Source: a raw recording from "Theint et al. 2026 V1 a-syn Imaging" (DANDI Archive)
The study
Lewy body dementias involve alpha-synuclein aggregates in cortical neurons and impaired visual perception. The authors injected primary visual cortex (V1) of Thy1-jRGECO1a mice with alpha-synuclein pre-formed fibrils, which seed aggregates, or a control solution, then imaged the awake mice through a cranial window over the following months.

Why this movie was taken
It is one of many recordings of spontaneous or visually evoked activity; nobody chose it for what it shows, so it may be uneventful. It shows upper layers of V1 in an awake head-fixed mouse 4 months after injection; which injection is not stated. Two-photon imaging of jRGECO1a, a red calcium indicator that brightens when neurons and their processes fire; aggregates are not reported. Left: fluorescence, fixed contrast. Right: same field, dF/F above each pixel's 30th percentile, 0% (black) to +74% (white), smoothed; faint flickering grain is photon noise. By protocol, gratings in one of 8 directions appear to the opposite eye for 1 s, then 3 s of gray; onset times and directions are not in the file. Excerpt of 59.6 s (raw frames 531-1130 of 1500, 10 Hz), 4 averaged per frame (0.4 s each), 150 frames; 1.1 µm pixels. Aligned in plane; motion in depth remains; bleaching uncorrected.

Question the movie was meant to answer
Which neurons or processes in this field change in calcium signal during grating viewing, when, and how strongly?

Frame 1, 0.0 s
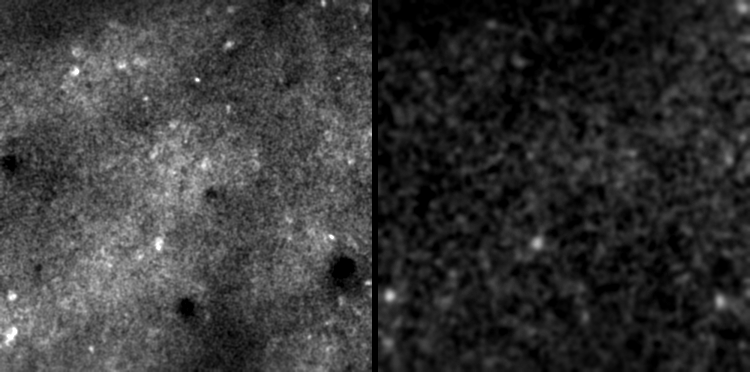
This is the upper cortex of V1, where the processes of excitatory neurons, dendrites and axons, weave a dense neuropil around scattered cell bodies and blood vessels. When a neuron fires, calcium enters through voltage-gated channels and binds jRGECO1a, which brightens within a fraction of a second and then fades, with a half-time of only about 0.1-0.2 s in Thy1-jRGECO1a lines [PMC6181368]; each frame here averages 0.4 s. In mouse V1 generally, many neurons prefer particular grating directions, and neighbours can have different preferences. The gratings therefore probe which elements respond, and how reliably, in a cortex that may or may not have been seeded with alpha-synuclein.

At this moment few neurons are firing, but the neuropil is already somewhat raised, about 9% above its baseline, so shared synaptic activity is probably under way. The round dark gaps are probably vessels crossing the plane, which lack indicator. Few cell bodies are clearly outlined; the compact bright spots could be small somata, dendrites cut in cross-section or, where they never change, jRGECO1a accumulated in lysosomes, which is bright but poorly responsive in mouse V1 [PMC4846379]. A few sources stand out from the neuropil: one near the centre, one at the left edge and one just below the largest vessel, with a weaker signal in the far corner. One frame cannot tie any of this to a grating.

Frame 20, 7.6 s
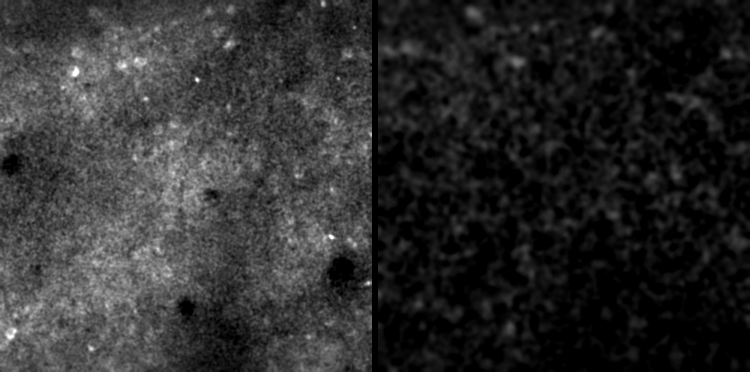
Small groups of neurons fire on a neuropil that rises and falls several times, and the largest rise so far has just ended. At 1.2 s two neighbouring cells right of the central small vessel brightened strongly, one beyond the top of the dF/F scale, with weaker partners toward the edge; by 2.4 s they had returned to baseline. At 3.2 s a cell near the upper-right edge fired as the neuropil rose modestly. The pair fired again at 5.2 s, more weakly, alongside a different, stronger cell nearer the centre and several in the lower-left corner, with the neuropil up about 10%. By 6.4 s a neighbour of that central cell was the most active.

At 7.2 s the neuropil rises across the whole field, by about 15%, yet only the central cell and a few others fire strongly; within 0.4 s most of this is gone. Dendrites and axons can carry shared input that brings few local somata to threshold.

The pair's recurrence about 4 s apart, and the neuropil rises at 3.2 and 7.2 s, both match the grating interval, so either may be visually driven, but two events cannot exclude spontaneous activity. Several active sources have bright rims and dim centres, as expected of somata whose nuclei exclude indicator, so more of the compact spots are cell bodies than first suggested.

Between the rises the neuropil fell to its lowest at 4.4 s, about 12% below baseline, probably withdrawn synaptic activity, though slight depth motion could contribute.

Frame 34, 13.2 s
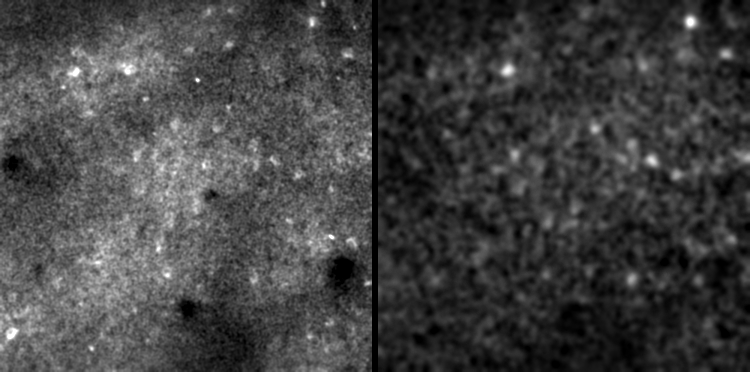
The network has gone from firing one or a few cells at a time to recruiting its largest set of neurons so far. Until 12.4 s, neurons fired in small, changing sets: at 9.6 s a cell near the upper-right edge with a few in the lower left; at 10.0 s a cell left of the central vessel; from 10.8 to 11.6 s a lower-left-corner neuron, joined at 11.2 s by one in the upper left; at 12.4 s a neighbouring pair above the central vessel. Most faded within a frame or two, as expected of short spike bursts. The neuropil dropped to another deep trough at 12.0 s.

At 13.2 s about ten scattered cells brighten together, two strongly, and the neuropil rises about 14% across much of the field. That diffuse rise is no larger than the one at 7.2 s, but more somata now reach strong firing on it. The upper-right-edge cell is active again, more weakly.

The modest neuropil rise at 11.2 s continues the series at 3.2 and 7.2 s, 4 s apart, whereas 13.2 s falls midway between those beats. Either the gratings follow the other series (1.2, 5.2, about 9.6, 13.2 s) or this activation is spontaneous, from arousal or running. Depth motion could add to the diffuse rise, but not easily to such selective cell signals.

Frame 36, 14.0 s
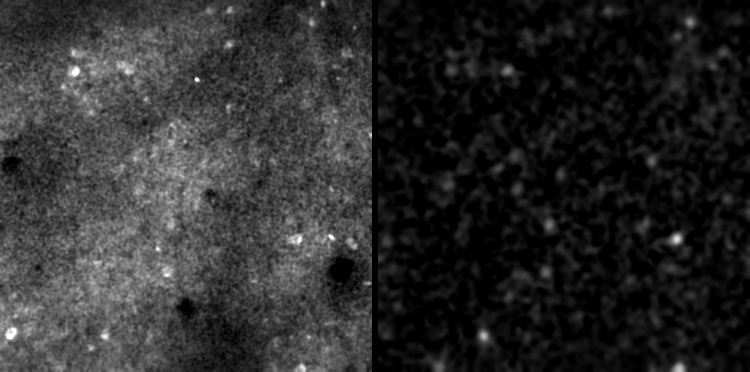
The broad activation was brief: the network returns to sparse firing within 0.8 s, as different neurons take over. The neuropil signal falls sharply by 13.6 s and is near baseline at 14.0 s, so the shared drive probably ended soon after 13.2 s, leaving calcium to be cleared and jRGECO1a to unbind it. Depth motion could exaggerate so fast a drop.

The cells do not fade together. The strong cell near the top right stays bright through 13.6 s, outlasting most of the neuropil signal, perhaps because it fired longer. The upper-right-edge cell peaks only at 13.6 s, so its weak signal at 13.2 s was the start of its response. As these decline, a cell beside the largest vessel, another in the lower left and one at the bottom edge brighten to 14.0 s.

This staggered recruitment argues against a uniform brightness change. Late cells could be responding to the end of a grating or firing spontaneously; without onset times, these remain guesses.

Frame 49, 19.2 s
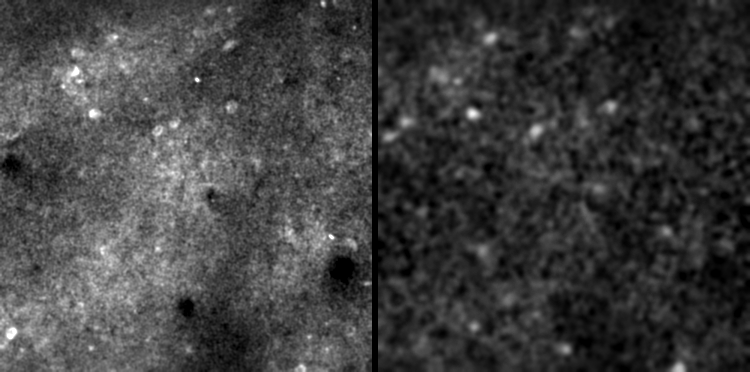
The network activates as a group twice, 4 s apart. From 14.4 s the neuropil is raised again, and by 15.2 s about seven scattered neurons fire on it, led by an upper-left neuron already strong at 14.8 s and the upper-right-edge cell. The upper-left neuron is weaker at 15.6 s and mostly gone by 16.0 s, as expected when spiking stops and calcium is cleared. The neuropil settles by 16.8 s. At 17.6 s a modest neuropil rise brings up little more than two bottom-edge cells.

At 19.2 s the same upper-left neuron is bright again with about eight others, mainly across the upper half, and the neuropil rises about 13%. Together with the rises at 3.2, 7.2, 11.2 and 15.2 s, this makes a regular 4 s series that matches the grating interval, so grating drive becomes the likelier cause. The 13.2 and 17.6 s rises fall between these beats and may be spontaneous or arousal-related.

Somatic rims, a thin process beside the central vessel and a line by the left-edge vessel also come into view at 19.2 s. The animal may have moved and shifted the focal plane slightly, so some of this apparent recruitment may be depth motion; the repeat firing of one neuron on two beats is better evidence.

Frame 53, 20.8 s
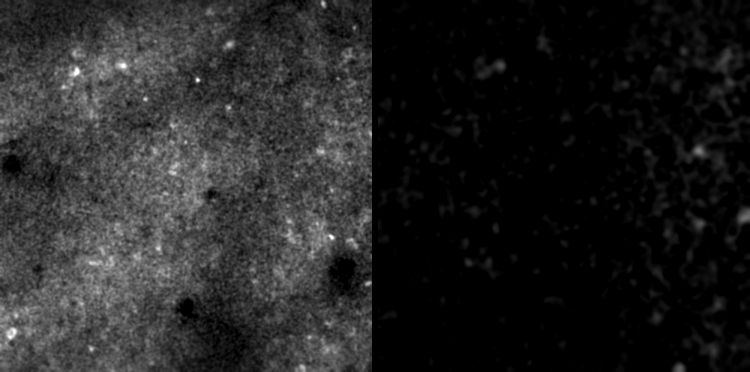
The neurons active at 19.2 s drop out almost at once, and the network falls back to sparse firing. The strong upper-left neuron and the pair of somata above the central vessel are mostly lost by 19.6 s, rims included. The same upper-left neuron fell just as steeply between 15.6 and 16.0 s, and jRGECO1a can lose most of its signal within one 0.4 s frame, so this speed alone does not require depth motion.

Single cells then take turns: one above the central vessel and two in the lower left at 19.6 s, one beside the largest vessel at 20.0 s, and one at the right edge at 20.4 s, still raised at 20.8 s. A bottom-edge neuron outlasts them, staying bright through 20.4 s, probably from repeated spiking.

The neuropil declines gradually to 20.4 s, then falls abruptly everywhere except along the right side. Most steady bright structures keep their contrast through this drop, so the neuropil has probably lost synaptic drive, with the right side following later. One compact upper-left structure does brighten as the neuropil falls; it could be a neuron firing out of phase or a sign of a small depth shift, so the depth of this trough should not be taken as exact.

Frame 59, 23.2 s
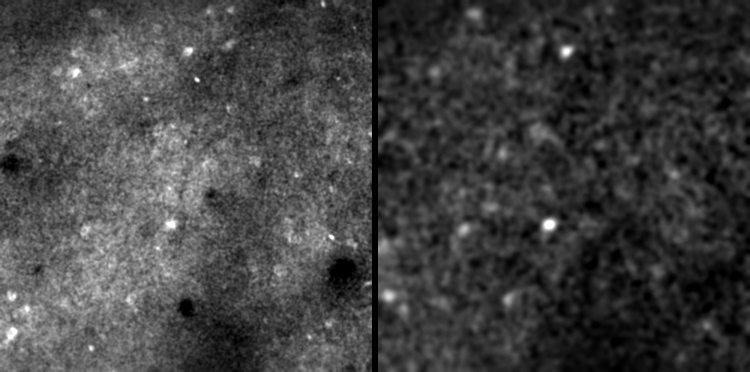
The network falls almost silent, then recruits a new set of neurons on a rising neuropil signal. At 21.2 s two neighbouring cells beside the largest vessel fire, one more strongly. They are weaker at 21.6 s and nearly gone at 22.0 s, a decay that fits a short burst followed by calcium clearance. The neuropil is then at its floor, starts rising at 22.4 s and is raised across the field by 22.8 s.

With that rise, one neuron below the small central vessel goes from a faint signal to beyond the top of the dF/F scale within 0.4 s and stays there. A second fires near the top edge at 23.2 s, with weaker cells mostly in the lower left. Shared excitation reaching only a few cells above spike threshold would explain this; depth motion may add to the diffuse part.

This comes 4 s after the 19.2 s activation and extends the regular series, again with a different leading neuron. Gratings of changing direction would recruit changing cells on a constant beat.

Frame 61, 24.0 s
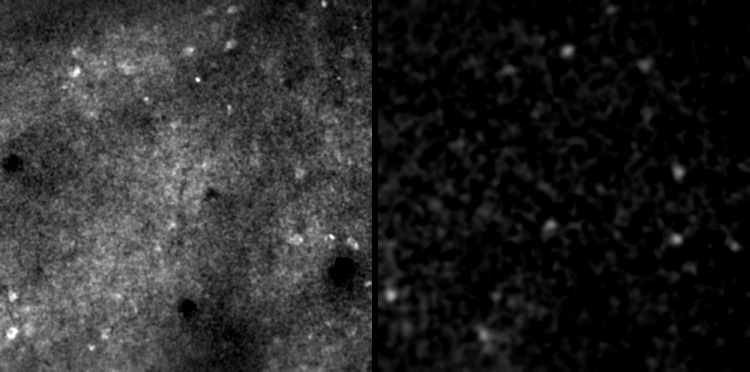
The shared activation ends as abruptly as earlier ones did, but its neurons peak in sequence first. The cell below the small central vessel is just past its peak at 23.6 s, while the top-edge cell strengthens and a lower-left-edge cell, moderately bright at 23.2 s, reaches the top of the dF/F scale. This staggering points to separate spike bursts on a common excitatory background.

By 24.0 s the neuropil has lost its rise, after falling first below the largest vessel, and all three cells are weaker: the first two lose about half their signal and the left-edge cell about a third. Cells at different stages of their bursts fading together suggests that their common drive has been withdrawn, leaving calcium to be cleared; losses of this size within 0.4 s are well within the speed of jRGECO1a. Somata near the largest vessel and one near the top become more distinct in raw fluorescence as the haze around them drops. Their dF/F rises are modest, so they are only weak evidence of firing, and a slight depth shift there cannot be excluded.

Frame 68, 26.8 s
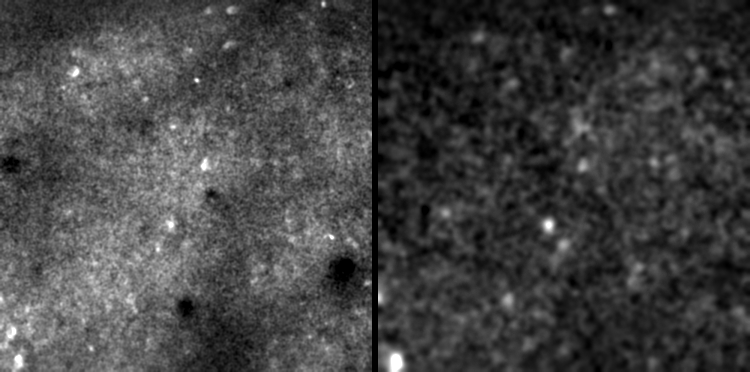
One neuron below the small central vessel builds up its signal again while others fire briefly around it. It is at its weakest at 24.0 s, strengthens by 25.2-25.6 s and is brighter still at 26.8 s, staying visible as the neuropil falls and recovers. Calcium from one burst would be gone within a second, so it probably keeps spiking.

Its neighbours act briefly: a cell beside the largest vessel peaks at 24.4 s and has faded by 24.8 s, and upper-left cells, including one rimmed soma, brighten at 25.6-26.0 s on a modest neuropil rise, then weaken by 26.4 s.

At 26.8 s the neuropil rises again, least in the upper left, and a lower-left-corner neuron goes from baseline to far above the top of the scale within 0.4 s. This is where a corner cell fired at 10.8-11.6 s, 16 s or four grating intervals earlier. Coming about 4 s after 22.8-23.2 s, the activation fits the grating cycle. Several resting structures also change in the same second, somata near the largest vessel vanishing as others appear, so some depth motion probably contributes.

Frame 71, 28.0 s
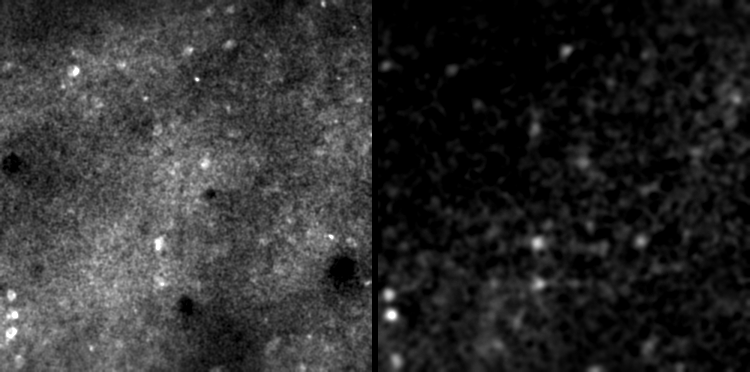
The shared activation lasts until about 27.6 s and recruits neurons in turn. The neuropil is raised across the field at 27.2 s, when a neuron near the top edge fires. By 27.6 s a left-edge cell and a close neighbour of the sustained neuron below the central vessel have joined. Both members of that pair are bright at once, so they are two active sources, not one that shifted. In the lower left, two cells light up at 27.6 s above a steadily bright soma that shows little dF/F, so resting brightness does not mean firing.

By 28.0 s the neuropil has collapsed, most completely in the upper left. The sustained neuron loses about two-thirds of its signal in 0.4 s and the rest by 28.4 s, while its neighbour persists. That is what clearance looks like once a long burst stops, given how fast jRGECO1a releases calcium, so its neighbour is probably still firing. Resting structures differ a little between 26.4 and 27.6 s, so a small focal shift may have changed which cells are seen. Neuropil rises near 19.2, 23.2 and 27.2 s strengthen the 4 s rhythm.

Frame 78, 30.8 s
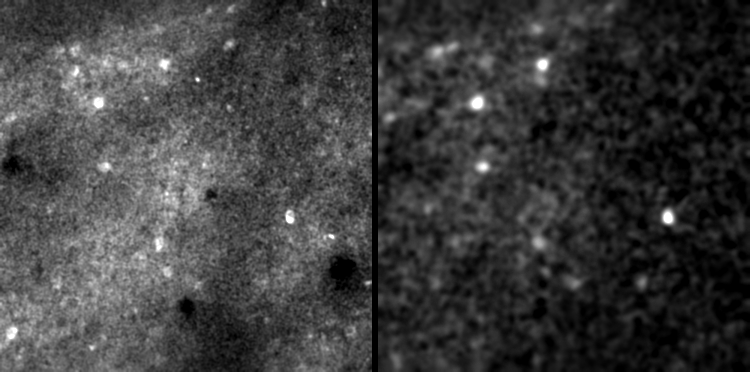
The network stays quiet for about 2 s, then fires as a group again, 4 s after the 26.8 s activation. The lower-left cells and the neuropil have mostly faded by 28.4 s. Two cells, one near the largest vessel and one between it and the central vessel, then fire briefly around 29.2-29.6 s, while the neuropil recovers only slowly through 30.4 s.

At 30.8 s four neurons jump beyond the top of the dF/F scale within 0.4 s, three in the upper left and a rimmed soma between the central and largest vessels. The neuropil rises about 11%, most in the upper left and least on the right, whereas at 26.8 s the upper left rose least. Gratings of different directions could recruit such different sets, and this beat strengthens the 4 s rhythm.

One compact upper-left source that was bright during the quiet period dims as the others appear. It may be a neuron that fires out of phase, or it may mark a small focal shift. The structures that never fire, including the small bright one near the rimmed soma, barely change, so the four strong signals are most likely real firing.

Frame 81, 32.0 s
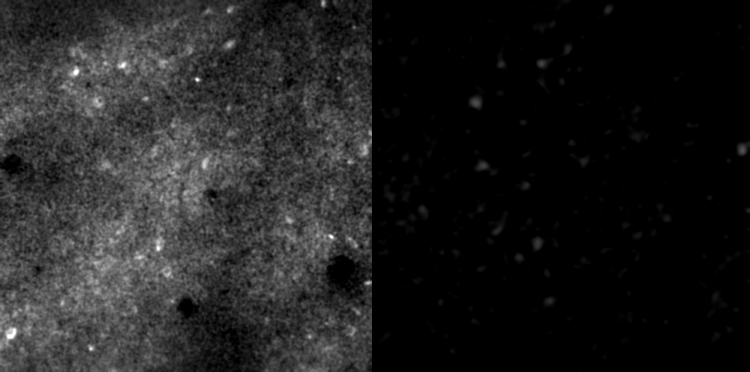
The shared activation spreads across the field by 31.2 s and collapses by 32.0 s, so the upper-left bias seen at 30.8 s was strongest in its early phase. Neuropil on the right joins late but stays weaker, perhaps because synaptic drive spread. The four strong neurons stay bright through 31.2 s, and two weaker sources at the left edge join them.

The neurons then part ways. The three upper-left cells weaken only modestly by 31.6 s, so they probably spike a little longer than the rimmed soma, which halves in 0.4 s, from about 83% to 42%, and falls to 11% by 32.0 s. These steps suit a burst that ends at about 31.2 s and calcium that is then cleared, faster than the frame interval.

By 32.0 s the neuropil is about 6% below baseline and the upper-left trio is faint, while a different compact source becomes distinct beside them in raw fluorescence. That source brightens when the rest falls silent, as it did near 20.8 s; out-of-phase firing or a small focal shift could explain it. Most resting structures stay unchanged, so the silence itself is probably real. The activation lasted about 1 s, the length of one grating.

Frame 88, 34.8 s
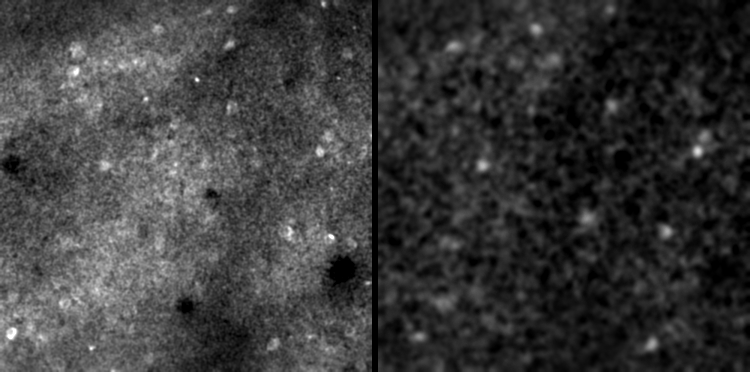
The network sinks into one of its deepest troughs by 32.8 s, about 11% below baseline, recovers unevenly, then fires as a group at 34.8 s, 4 s after the last activation. Neuropil calcium is already rising at 33.2-33.6 s, mainly on the right and below, as a cell near the largest vessel fires and then a single neuron between the central vessel and the right edge; that neuron is weak by 34.0 s, as expected of a short burst. The neuropil signal then reaches the whole field and partly recedes on the right by 34.4 s.

At 34.8 s seven to ten scattered neurons brighten together, including a right-side pair and one below the central vessel. Shared excitation, perhaps grating-driven, would explain this. Several rimmed somata also come into view as compact sources left of the central vessel fade, but resting structures elsewhere keep their contrast, so a focal shift need not have contributed much. The neuron left of centre that belonged to the upper-left trio at 30.8-31.6 s is active again: weak at 34.0-34.4 s, then stronger. Firing on two successive beats suggests that it responds to more than one direction, or is driven by arousal as well.

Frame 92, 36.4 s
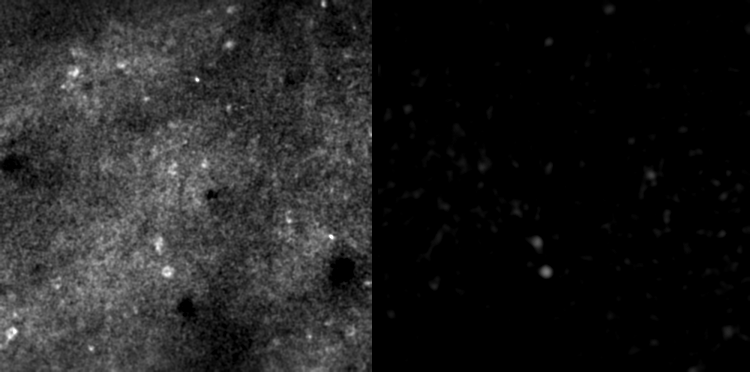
The shared activation outlasts its start by about 0.8 s, then collapses. Its neurons follow different time courses: the cell between the central and largest vessels strengthens from 34.8 s to the top of the dF/F scale at 35.6 s, even as the neuropil around it declines, which fits continued spiking. A cell near the top is recruited by 35.2 s and lasts through 35.6 s, while the neuron left of centre fades more gradually, as expected if it spikes a little longer.

The neuropil retreats from the right first, then falls nearly everywhere by 36.4 s. Collapses at about 24, 28, 32 and 36 s show that the ends of these activations also follow the 4 s rhythm, as falling grating-driven input or movement locked to the gratings would predict.

A bright right-side cell loses about three-quarters of its signal between 35.6 and 36.0 s and the rest by 36.4 s, so its burst probably stopped near 35.6 s; jRGECO1a clears fast enough in these mice to allow this. Two cells, one clearly rimmed, then stand out below-left of the central vessel as the haze around them drops. Their dF/F is moderate, so they may be firing weakly.

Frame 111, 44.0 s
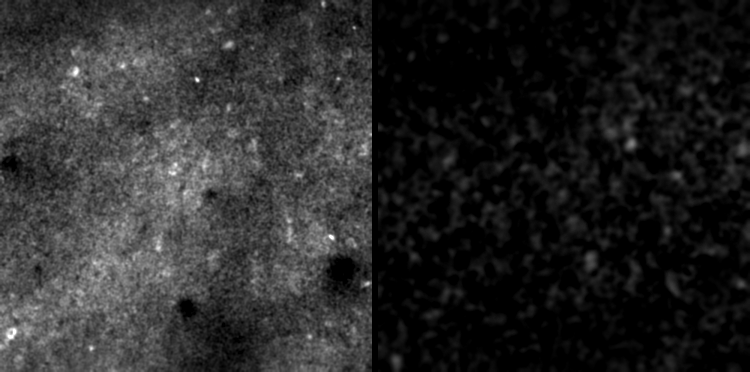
The neurons separate from the neuropil rhythm: the strongest single response so far falls between beats. The pair below-left of the central vessel fades by 37.6 s, when a right-edge cell is near the top of the dF/F scale. At 38.8 s the neuropil is raised mainly in the upper left, and at 39.2 s it rises about 9% across the field, 4 s after the last activation, yet hardly any cell fires strongly. This grating, if there was one, drove synaptic input without recruiting these somata. By 40.0 s the weak rise has moved to the lower left, and a rimmed soma above-left of the central vessel is active.

A neuron right of the central vessel fires from 40.4 s and peaks at 40.8 s at roughly 150% dF/F, twice the display limit, still strong at 42.0 s; others fire beside the largest vessel at 41.6 s. The neuropil is only modestly raised, which suggests sparse, perhaps spontaneous firing.

At 42.8 s the neuropil is broadly but weakly raised again, and the lower-left-corner neuron jumps beyond the scale beside a nearly unchanged soma, exactly 16 s after its onset at 26.8 s. The field-wide collapse follows at 43.6 s, and the neuropil partly recovers, mostly on the right, at 44.0 s. The 4 s rhythm therefore continues here, with weaker activations.

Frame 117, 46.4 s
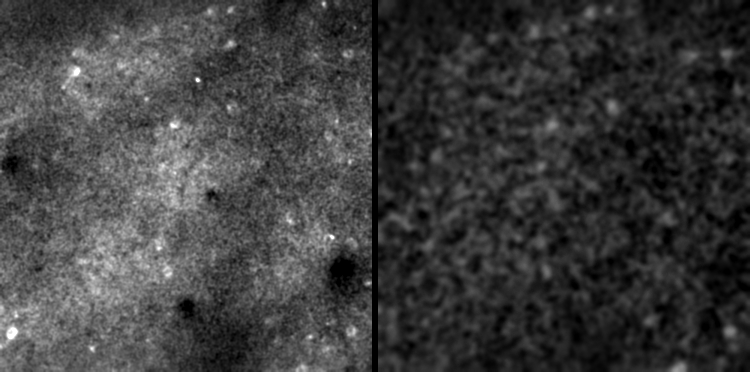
The network stays quiet, stirs weakly, then begins a new shared activation. After the collapse at 43.6 s the neuropil hovers near baseline at 44.0-44.4 s. A modest, broad neuropil rise at 44.8 s recedes by 45.2-45.6 s without strong firing; weak subthreshold input could produce it.

At 45.6 s two right-side neurons brighten on a quiet background. By 46.0 s the neuropil is raised, most on the left, and three scattered cells stand out: one near the top, one above-left of the central vessel and a rimmed soma below it. All three weaken sharply by 46.4 s while the neuropil stays raised and becomes more even, so shared drive outlasts these brief bursts. The rimmed soma has sharpened and faded repeatedly in raw fluorescence, and resting structures differ slightly at 46.0 s, so a little depth motion may contribute to that frame.

This rise begins shortly before the beat expected near 47 s, supporting the 4 s rhythm.

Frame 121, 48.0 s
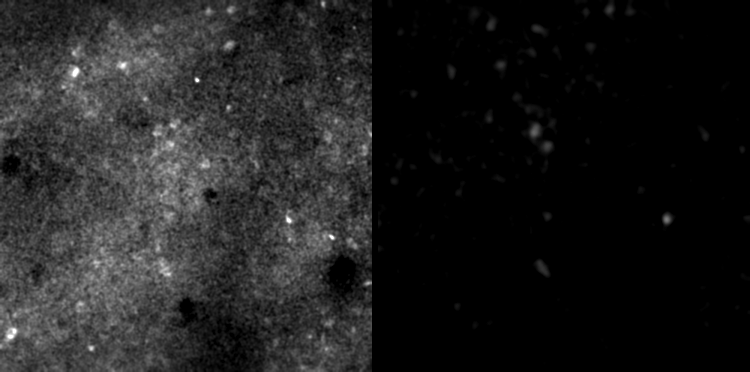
One neuron between the central and largest vessels now dominates the shared activation, probably firing a sustained burst. It is at the place of the rimmed soma that fired at 30.8-31.2 s, and its new jump comes 16 s, or four grating intervals, later. Weakly raised at 46.4 s, it passes the top of the dF/F scale at 46.8 s and holds there through 47.6 s, with a bright rim around a dim centre at 47.2 s, as expected where the nucleus excludes indicator. It stays strong as the surrounding neuropil fades, so it does not merely follow the background. A cell above-left of the central vessel is active at 46.8-47.2 s, then weakens as an upper-left cell brightens at 47.6 s.

The neuropil falls first on the right and below, then everywhere by 48.0 s, to about 7% below baseline. Strong firing from 46.8 s and collapse near 48 s keep to the 4 s rhythm, consistent with grating drive or locked movement.

The dominant soma fades in steps, from about 85% at 47.6 s to 38% at 48.0 s, as clearance after a burst predicts. An upper-left source sharpens without much dF/F at 48.0 s, so a small focal shift remains possible, but most resting structures do not change.

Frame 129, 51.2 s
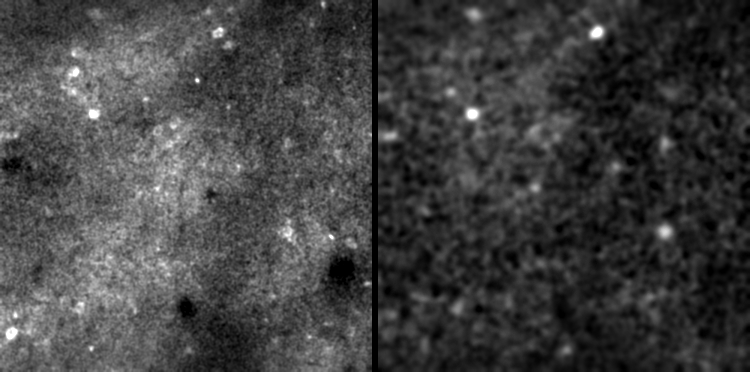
The network goes almost silent, then rebuilds into another shared activation 4 s after the last. Neuropil dF/F reaches its floor at 48.4 s, about 10% below baseline, recovers weakly by 49.2-49.6 s, then recedes on the right at 50.0 s. Only faint cells stand out, including a rimmed soma below the largest vessel at 49.2-49.6 s.

By 50.8 s the neuropil is raised broadly and a left-edge neuron leads, still active at 51.2 s. Three others then become strong: one in the upper left, one near the top, which passes 100% dF/F, and one between the central and largest vessels. The latter two were weakly raised at 50.8 s, so diffuse excitation precedes strong firing here, as expected if shared, perhaps grating-driven, input brings a few neurons above spike threshold.

The upper-left cell fired on the last beat too, at 47.6 s, as it had on two successive beats at 15.2 and 19.2 s, 32 s earlier. If eight directions run in a fixed order at 4 s intervals, 32 s is one full round, so this neuron may be answering the same two gratings. Its jump is also good evidence of firing, since it was already faintly visible.

